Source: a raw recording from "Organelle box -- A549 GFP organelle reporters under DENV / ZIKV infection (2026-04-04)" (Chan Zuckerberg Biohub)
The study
Live human A549 lung adenocarcinoma cells, each well carrying one GFP-tagged organelle marker, were imaged every 6 h uninfected, with Dengue virus or with Zika virus. The collection allows organelles to be compared between conditions over time.

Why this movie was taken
It is one of 18 Dengue fields for this marker (wells B2 and B5); this one is from B2. It was not selected for what it shows and may be uneventful. Left panel: GFP-tagged GOLGA2, a Golgi marker, as the archive's maximum projection, which may not span the full cell depth; gamma 0.7, fixed contrast, and the brightest parts can saturate. Right panel: the same field in label-free phase, one plane, reconstructed from brightfield. Scale 0.352 µm per pixel. Five frames, at 0, 6, 12, 18 and 24 h after the first frame. Virus was added a few hours before filming; the exact delay and dose are not given. No channel reports which cells are infected. Cells can move, divide or detach unseen between frames. Bleaching, drift and focus are uncorrected. Matching uninfected and Zika fields exist; fields of one well may overlap and are not independent replicates.

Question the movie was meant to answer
Do the Golgi marker's distribution and brightness, and the cells' appearance in phase, change over 24 h in a Dengue-exposed well, and if so how and in which cells?

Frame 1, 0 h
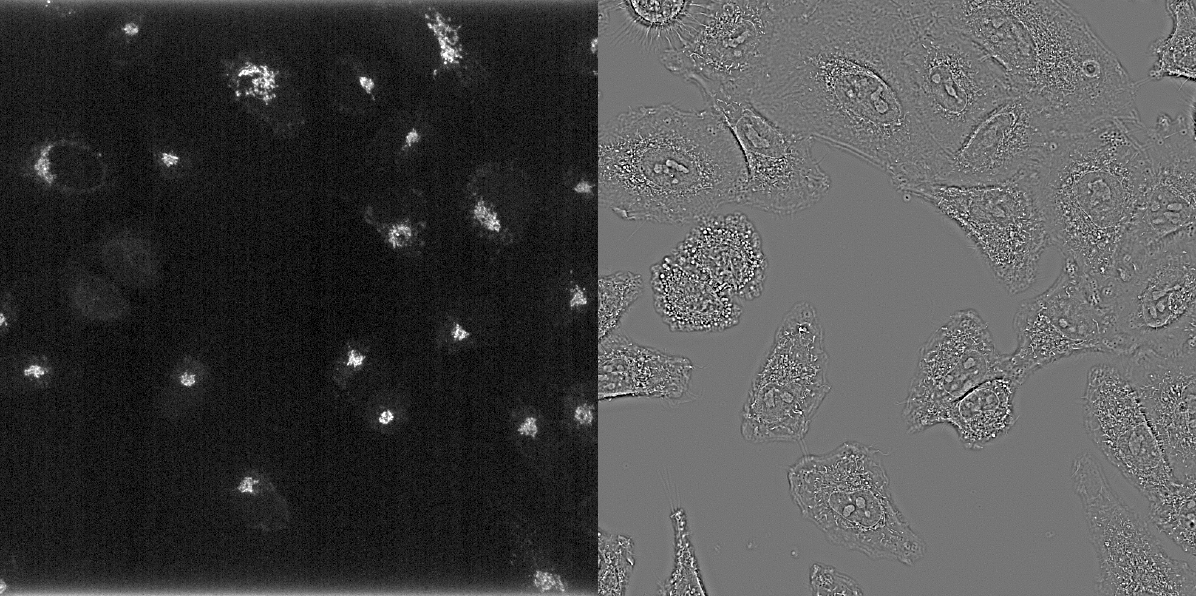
These are A549 lung epithelial carcinoma cells, each with a Golgi reporting through GFP-tagged GOLGA2 (GM130), a matrix protein on the cis face, where cargo arrives from the ER. In other cells, GOLGA2 helps tether incoming vesicles and link stacks into a ribbon, which microtubules and dynein gather near the centrosome. Dengue replicates on remodelled ER membranes, and its particles mature through the Golgi, where furin cleaves prM. The experiment asks whether exposure disperses, compacts or dims this compartment, and whether cell health changes too.

A few hours after virus addition, most cells keep an intact secretory centre: one compact GOLGA2 cluster beside the nucleus. Some large, spread cells carry looser, reticular ribbons, and one has a Golgi crescent continuing as a faint rim around its nucleus. This variety is the baseline, probably reflecting cell size and expression level, and uninfected fields of the same age show it too.

In phase, most cells are flat and adherent with clear nucleoli, some joined in a sheet and others isolated. One rounded cell with retraction fibres is probably in mitosis. The exception is a contracted, densely granular pair with only diffuse signal and no Golgi cluster. Granular, cluster-free cells also occur in an uninfected well, so they need not reflect dengue; weak marker expression is likely, and stress or recent division remains possible.

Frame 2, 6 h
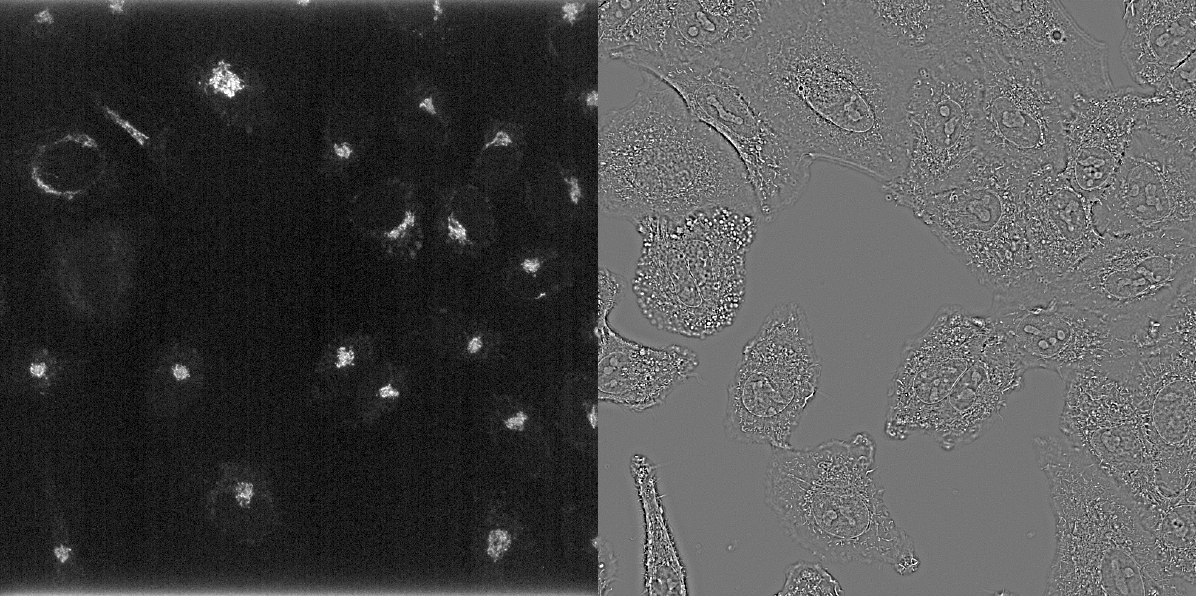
Over these 6 h the secretory system stays assembled: nearly every cell with a GOLGA2 cluster still gathers it beside the nucleus, with no field-wide scattering or dimming. Individual Golgis are reshaped in different directions, which looks more like changing cell shape and migration than a shared viral effect. The cell squeezed along its large neighbour becomes narrow, and its compact Golgi appears drawn into a bar along its long axis, probably following its microtubules. The large spread cell's open ribbon packs more tightly, while its neighbour's perinuclear crescent now nearly encircles the nucleus.

The granular pair has become one broad, still attached mass with vesicles crowded at its edge; whether the cells overlapped, fused or one left was not seen. It still lacks a Golgi cluster, which makes recent division unlikely, since daughter cells usually rebuild theirs within hours. Stress or weak expression remains possible.

The rounded cell has been replaced by flat cells, consistent with mitotic exit.

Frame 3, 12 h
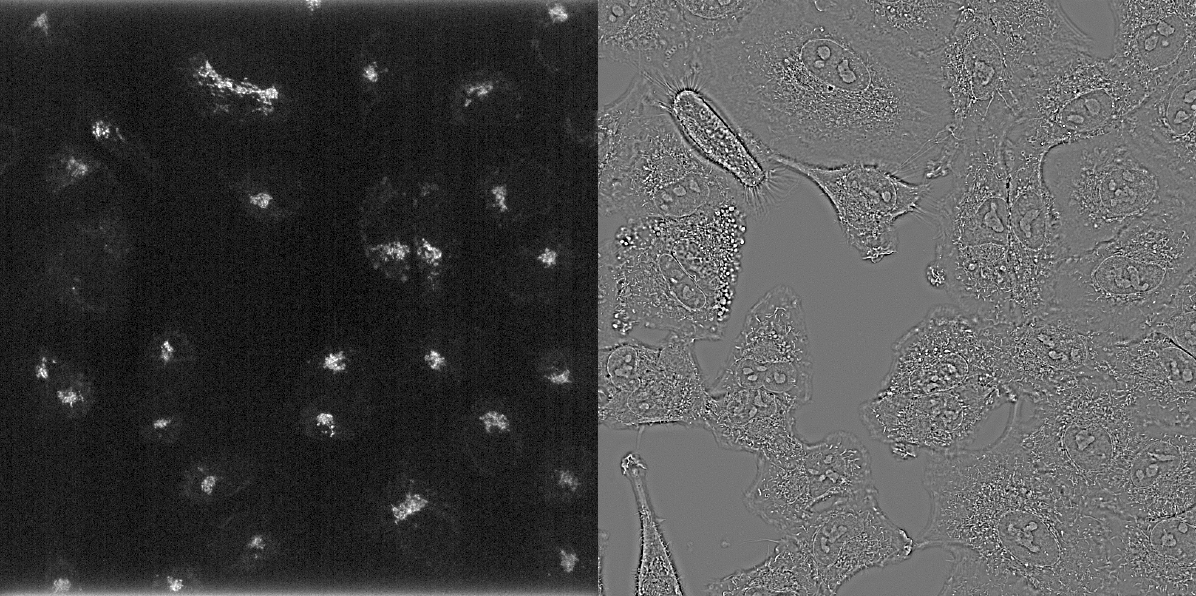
Most A549 cells keep a gathered juxtanuclear Golgi, with no field-wide scattering. GOLGA2 brightness within the clusters is about 12% below 0 h, but three uninfected fields fall by 13-15%, so bleaching or culture age explains this better than dengue. Shape changes stay cell-specific: the large spread cell's packed cluster opens into a long ribbon along its nucleus, while its neighbour's near-complete perinuclear ring is replaced by a loose one-sided cluster, if this is the same cell. Such opposite changes suggest reversible ribbon remodelling, probably through microtubules and cell shape, rather than progressive viral fragmentation. One adjacent pair carries looser Golgis with outlying puncta, a local dispersal already hinted at by 6 h; infection, crowding or stress could explain it.

Beside the large cell, a rod-like cell, probably the squeezed one, has contracted onto retraction fibres, with a compact Golgi near one end. The granular mass flattens and its nucleus and nucleoli become clear, arguing against advancing death; it shows a GOLGA2 speck or two but no Golgi cluster.

Cells spread into open space, and some lone cells give way to two with smaller Golgis, probably through unseen division, though migration is possible.

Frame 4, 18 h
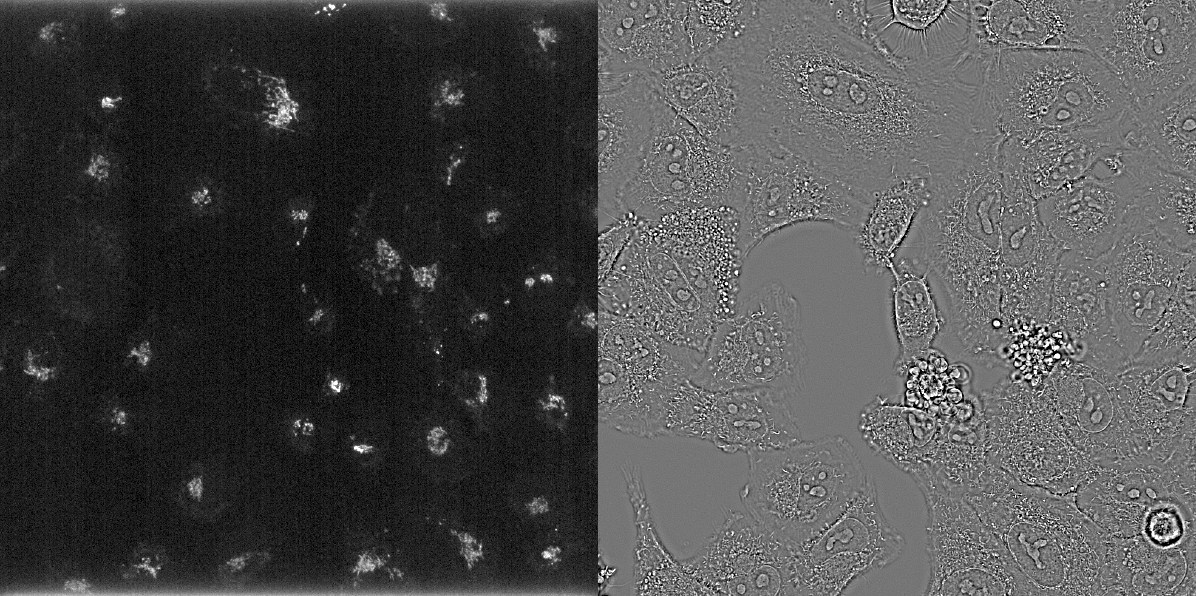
The main change is local cell death: two neighbouring cells, one inside the crowded sheet and one at its free edge, have broken into clusters of blebs, an apoptosis-like form. At one site a compact 12 h Golgi gives way to a few GOLGA2 puncta; at the other the marker remains as a small, bright clump. In other cells caspases cleave several golgins (PMC4635215), which could explain the fragmentation. Both other dengue fields examined hold similar bleb clusters at this time and three uninfected fields show none as clear, so dengue is a likely contributor, although no reporter identifies infected cells.

Surviving cells keep juxtanuclear Golgis, but these begin to loosen: 8 of 33 are split into three or more pieces, against 3 of 27 at 12 h, and brightness within clusters falls by a further sixth or so. The uninfected fields show no such rise in splitting or drop in brightness over this interval. The looser pair turns granular yet stays gathered. The large cell draws its long ribbon to one side of the nucleus, with fine tubules trailing out, which still looks like ordinary remodelling.

Division continues beside this. A rounded cell on retraction fibres carries separate, bright GOLGA2 puncta, as expected when mitosis disassembles the ribbon. Two narrow cells sit end to end, their Golgis sending puncta toward the thin junction, so they are probably daughters in late separation, though the division was unseen.

The granular mass persists without a Golgi cluster, but internal boundaries suggest overlapping cells rather than one.

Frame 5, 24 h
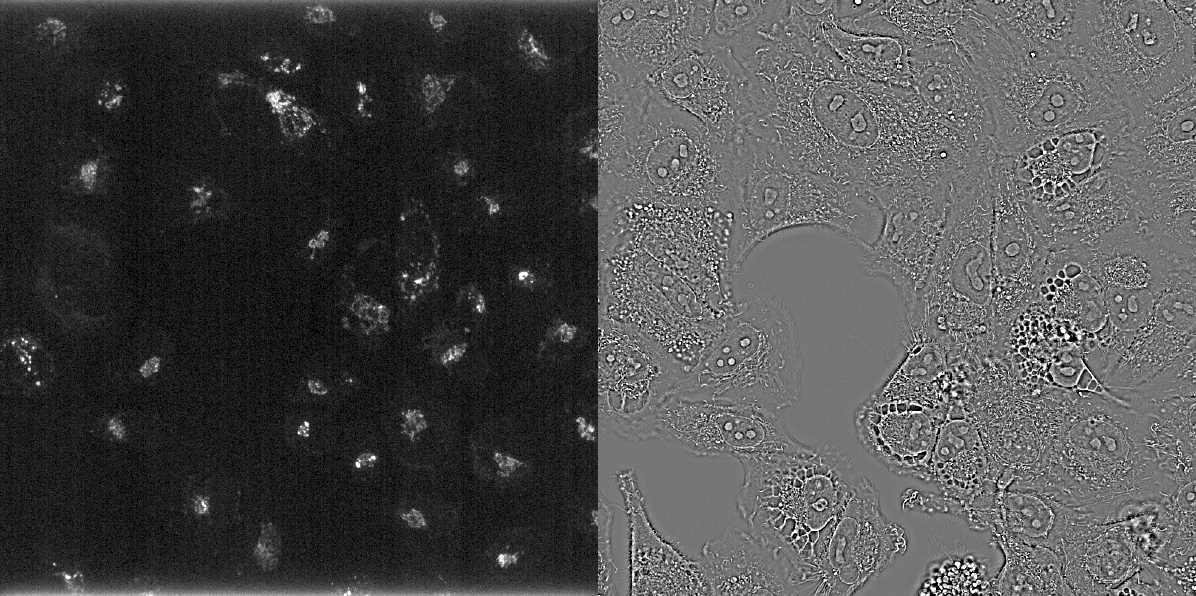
At least six cells now fill their cytoplasm with large, clear vacuoles, roughly 2-5 µm across, a change not evident at 18 h. The vacuoles form rings and arcs toward the cell margin, enclosing the nucleus and a granular, vacuole-free zone where the Golgi sits. Vacuolation is patchy: affected cells lie next to smooth ones, some beside the earlier bleb clusters. Two other dengue fields, one from a second well, vacuolate by the same time, while three uninfected fields do not, although one is at least as crowded. This makes dengue exposure a likely cause and crowding an unlikely one. Zika can swell the ER into such vacuoles before a paraptosis-like death (PMC6971992), but ER origin is not shown here, and macropinocytosis or uptake of dying neighbours could contribute.

Most vacuolated cells retain compact juxtanuclear GOLGA2, and the vacuoles show no obvious GOLGA2 rim, so they are probably not swollen cis-Golgi. Elsewhere loosening persists, with 10 of 35 Golgis in three or more pieces. One member of the looser pair now carries bright puncta and a faint perinuclear rim, so its dispersal has advanced; a mildly vacuolated cell at the opposite edge has broken its 18 h crescent into separate bright puncta. Vacuolation and Golgi scattering therefore only partly coincide.

The bleb clusters have largely broken up, and a new densely blebbed cell appears. The presumed daughters no longer share a puncta-lined junction; one has spread. The granular cells remain attached with only diffuse signal. Overall, Golgi gathering persists in most cells while stress and death spread locally, without proof of which cells are infected.

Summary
GOLGA2 marks the cis-Golgi, the secretory hub that dengue particles pass through after assembly at the ER. In other cells, microtubules and dynein gather the Golgi beside the nucleus. Here that organisation largely persists from 0 to 24 h, while individual Golgis remodel. The large spread cell's ribbon packs at 6 h, lengthens at 12 h and gathers to one side at 18 h, which suggests reversible remodelling, probably coupled to cell shape. A neighbour's crescent nearly encircles the nucleus at 6 h, then is apparently replaced by a loose cluster.

Cells spread into open space. Rounded cells on retraction fibres at 0 and 18 h, the latter with its Golgi split into separate puncta, suggest continued division, though none was seen directly. At 18 h two neighbouring cells are reduced to apoptosis-like bleb clusters, and Golgis across the field begin to loosen. By 24 h at least six cells hold large clear vacuoles, another cell is blebbed, and a few Golgis, including one of the looser pair, are scattered into puncta. Stress therefore appears late and locally, while most cells stay attached and keep a gathered Golgi.

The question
The movie answers partly, and comparison fields help. Early ribbon reshaping is cell-specific. From 18 h Golgis loosen: those in three or more pieces rise from 2 of 20 at 0 h to 8 of 33 at 18 h and 10 of 35 at 24 h. In three uninfected fields the total is 2 of 92 at 18 h and 12 of 103 at 24 h, so the contrast is clear at 18 h but overlaps between fields at 24 h; dividing and dying cells are included. Brightness within Golgis falls about 29% over 24 h here and 21-23% in two other dengue fields, against 2-9% in the uninfected fields. All dim alike to 12 h, and only the dengue fields keep dimming. The size of this difference depends on how Golgis are outlined, focus is uncorrected, and looser ribbons may simply spread the marker. In other work dengue and Zika disperse GM130 in Vero and BHK-21 cells, and dengue NS1 alone can do so (PMC8648732).

Phase changes are clearest. Vacuolated cells appear by 24 h in all three dengue fields examined, from two wells, and in none of the three uninfected fields, also from two wells; bleb clusters follow a similar pattern at 18 h. Dengue exposure is therefore the likely cause, but two wells per condition are few, and which cells are infected remains unknown.

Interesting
1. Vacuoles crowd some cells at 24 h, yet most of these cells keep gathered GOLGA2 in a vacuole-free zone beside the nucleus, and the vacuoles lack an obvious GOLGA2 rim. Swollen ER, as described for Zika (PMC6971992), macropinosomes or endolysosomes are candidates. I am confident of the vacuoles and fairly confident of the link to dengue exposure, but not of their origin. ER, LAMP1 and dextran-uptake imaging with dengue NS3 or envelope staining would test this.

2. Some vacuolated cells touch the 18 h bleb sites. They may be engulfing remains or responding to dying neighbours, but vacuoles also appear away from those sites, so confidence is low. Minute-scale imaging with a caspase reporter and pH-sensitive labelling of dying cells could separate engulfment from shared stress.

3. The granular cells survive 24 h with diffuse signal and no clear GOLGA2 cluster. Similar granular, cluster-free cells occur in an uninfected well, so dengue is not needed to explain them; weak tag expression with autofluorescence seems likelier than loss of the Golgi, with moderate confidence. Antibodies to endogenous GOLGA2 and a trans-Golgi protein, with lipid-droplet and lysosome dyes for the granules, would decide.

